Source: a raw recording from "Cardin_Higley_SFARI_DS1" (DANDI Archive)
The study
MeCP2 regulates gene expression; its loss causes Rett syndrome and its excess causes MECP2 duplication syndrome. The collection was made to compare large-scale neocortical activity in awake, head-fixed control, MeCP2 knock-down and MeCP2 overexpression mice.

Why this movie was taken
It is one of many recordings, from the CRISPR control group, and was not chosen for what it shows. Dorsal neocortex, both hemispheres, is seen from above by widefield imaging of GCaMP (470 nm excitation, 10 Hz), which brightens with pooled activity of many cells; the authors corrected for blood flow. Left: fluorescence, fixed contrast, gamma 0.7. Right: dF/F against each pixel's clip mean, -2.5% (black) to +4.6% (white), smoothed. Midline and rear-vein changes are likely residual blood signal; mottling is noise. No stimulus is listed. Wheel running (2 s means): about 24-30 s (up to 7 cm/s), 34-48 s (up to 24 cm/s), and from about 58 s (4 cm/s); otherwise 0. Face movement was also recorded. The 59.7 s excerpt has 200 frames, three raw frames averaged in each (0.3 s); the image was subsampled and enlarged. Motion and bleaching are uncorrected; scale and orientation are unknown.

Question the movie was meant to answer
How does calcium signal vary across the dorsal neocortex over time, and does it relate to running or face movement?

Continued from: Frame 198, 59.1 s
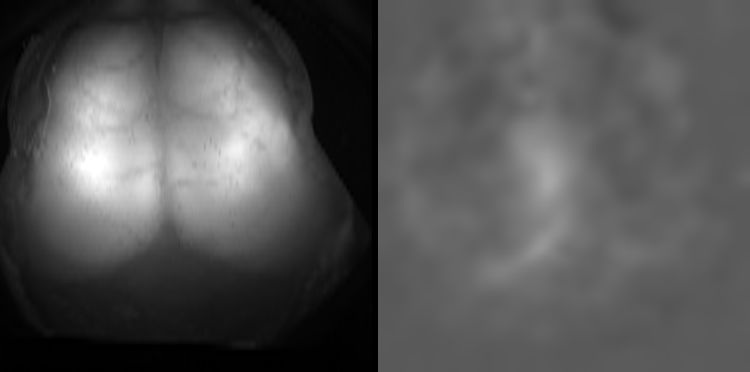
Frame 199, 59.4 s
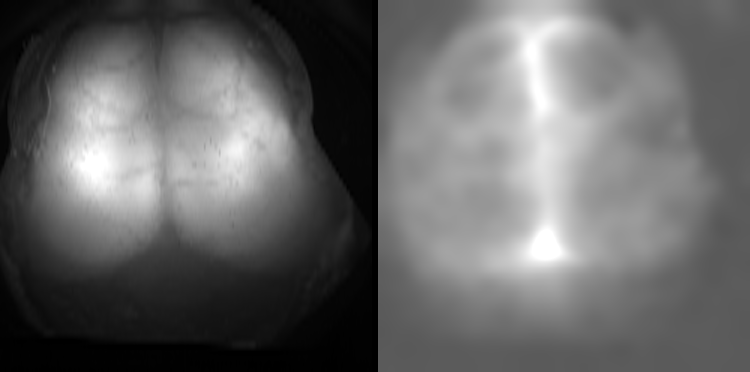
The neocortex brightens abruptly across both hemispheres within 0.3 s, from near its mean to roughly 1.5-2% above it. The step closely resembles the one at 24.9 s in the first run, in size and speed, so it may mark the first vigorous steps of this third bout and a sudden arousal or locomotor drive to many neurons together, though 2 s wheel averages cannot time them.

Paired frontal patches and, most clearly, a lateral area in one hemisphere rise less than central cortex, as in both earlier runs. That repeated pattern favours some neuronal recruitment.

Much of this rise is probably not neuronal, however. The anterior sinus and the rear confluence exceed the scale, the whole midline between them brightens, and so do the cortex's front edge and the tissue behind it. No central-lateral focus stands out, unlike at 25.8 s or 35.4 s. Sudden displacement of venous blood, or vertical movement of the brain, incompletely corrected, would fit this layout, while the tissue pattern hardly shifts sideways. The size of the neuronal response cannot be judged here.

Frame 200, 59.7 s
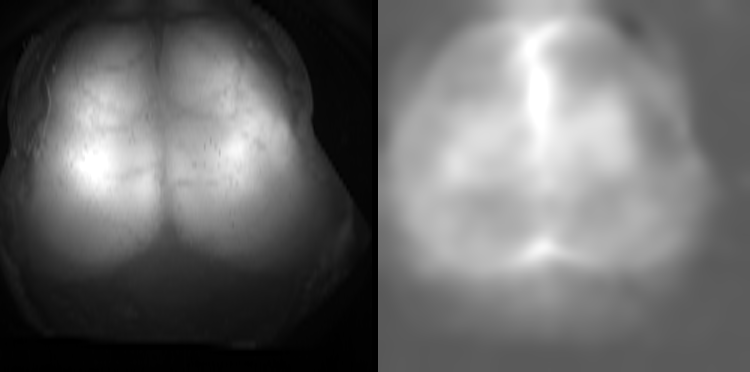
The third run now recruits the same central regions as the first two: within 0.3 s, mirrored central to central-lateral areas climb from about 2% to roughly 3.5% above their means. Limb somatosensory and motor neurons, driven by stepping and arousal, probably add this focal calcium signal to the broad rise. Paired posterior areas gain little, about 0.5%, and frontal patches and one lateral area still lag.

The rear confluence shrinks and dims as central cortex rises, so blood there does not drive the gain. The anterior sinus stays beyond the scale's top, however, so blood or movement may still lift medial tissue, and the clip ends before persistence can be tested.

Across the clip, all three runs bring broad, centrally biased rises of 2-3%. Resting swings are just as widespread but smaller, running between about -1.8% and +0.9%. Over 2 s averages, cortical signal follows face movement (correlation about 0.85) at least as well as wheel speed (about 0.7). The mouse moves its face most while running, and across the resting periods alone the face correlation is only about 0.2, so this clip cannot say whether face movement without running matters.

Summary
Cortical neurons take up calcium when they fire and receive input. GCaMP pools this across many cells, while thalamic, callosal and neuromodulatory links can coordinate areas on both sides. At rest, this control mouse's neocortex was never steady: broad bilateral lows of about 1-1.5% came and went (1.5, 4.8, 6.3, 12.9, 18.9 s), and frontal and central areas at times moved in opposite directions (5.7, 9.0, 15.9 s). In the first run, signal jumped at 24.9 s and peaked at 25.2-25.5 s, about 3% broadly and at least 4.6% in mirrored central-lateral foci. It faded by 29.4 s, and a low of -1.8% followed at 30.3 s. The second run brought similar central recruitment (35.4-36.3 s), fading to about 1% by 38.4 s as the wheel averaged its fastest, and a trough of about -1.7% at 48.6-49.2 s. The third raised cortex abruptly at 59.4 s and central areas further at 59.7 s. Arousal and limb-related input probably drove these rises. Sinus and rear-vein signals often changed too, so residual blood or vertical brain movement probably altered some amplitudes; sideways movement was negligible.

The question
Partly. Calcium signal varies both as swings shared across the two hemispheres and as regional patterns. It relates to running: all three runs include broad, centrally biased rises (24.9-25.5, 35.4-36.3, 59.4-59.7 s), with frontal areas lagging, and 2 s cortical averages correlate with wheel speed at about 0.7. The rise is front-loaded rather than proportional to speed, as in other mice, where activity falls from starting to steady walking [PMC10120783]; still, at 41.1 s it remained more than 1% above rest. Cortex correlates even better with recorded face movement (about 0.85, and about 0.7 after allowing for wheel speed). But face movement and running rise together, and across the 19 resting averages the correlation is only about 0.2. Face movement stayed high over 26-30 s while cortex faded, so neither measure sets the signal alone. Broad lows and regional shifts also occur at rest. The 2 s averages prevent exact timing, three runs are few, and vascular changes are strongest in some of the same frames (24.9, 59.4 s). One control mouse cannot address MeCP2.

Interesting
1. Paired central-lateral areas dip at rest (0.0, 51.9 s) and after running (48.6-49.2 s), but lead the rise during runs (25.5, 35.4, 59.7 s). Similar mirrored foci appear during running in clips from two other control mice. They may be limb sensorimotor cortex. Confidence is moderate to high for the pattern, low for identity. Test by atlas registration, limb-touch mapping and paw tracking.

2. One compact lateral area lags cortex by roughly 0.7-1% in all three runs, yet at rest it repeatedly rises alone (6.0, 14.4, 20.4, 57.6 s), usually with at most a weak partner. Reduced optical gain near the window edge could explain the lag but not the isolated rises, so a local population, perhaps face or whisker sensory cortex that is relatively suppressed during running, is plausible. Confidence is moderate for the pattern, low for the cause. Test with frame-by-frame whisker and face tracking, calcium-insensitive excitation, then two-photon imaging of interneurons and pyramidal cells.

3. Broad lows follow the first two runs (30.3, 48.6-49.2 s), perhaps through neuromodulator withdrawal. They are only slightly deeper than resting lows, the rear veins darken with them, and other control clips show such a low after some runs but not all. In other mice, self-chosen stopping keeps cortex raised [PMC10120783]. Confidence is low. Test by aligning many stops to full-rate wheel, pupil and face data, with acetylcholine or noradrenaline sensors.

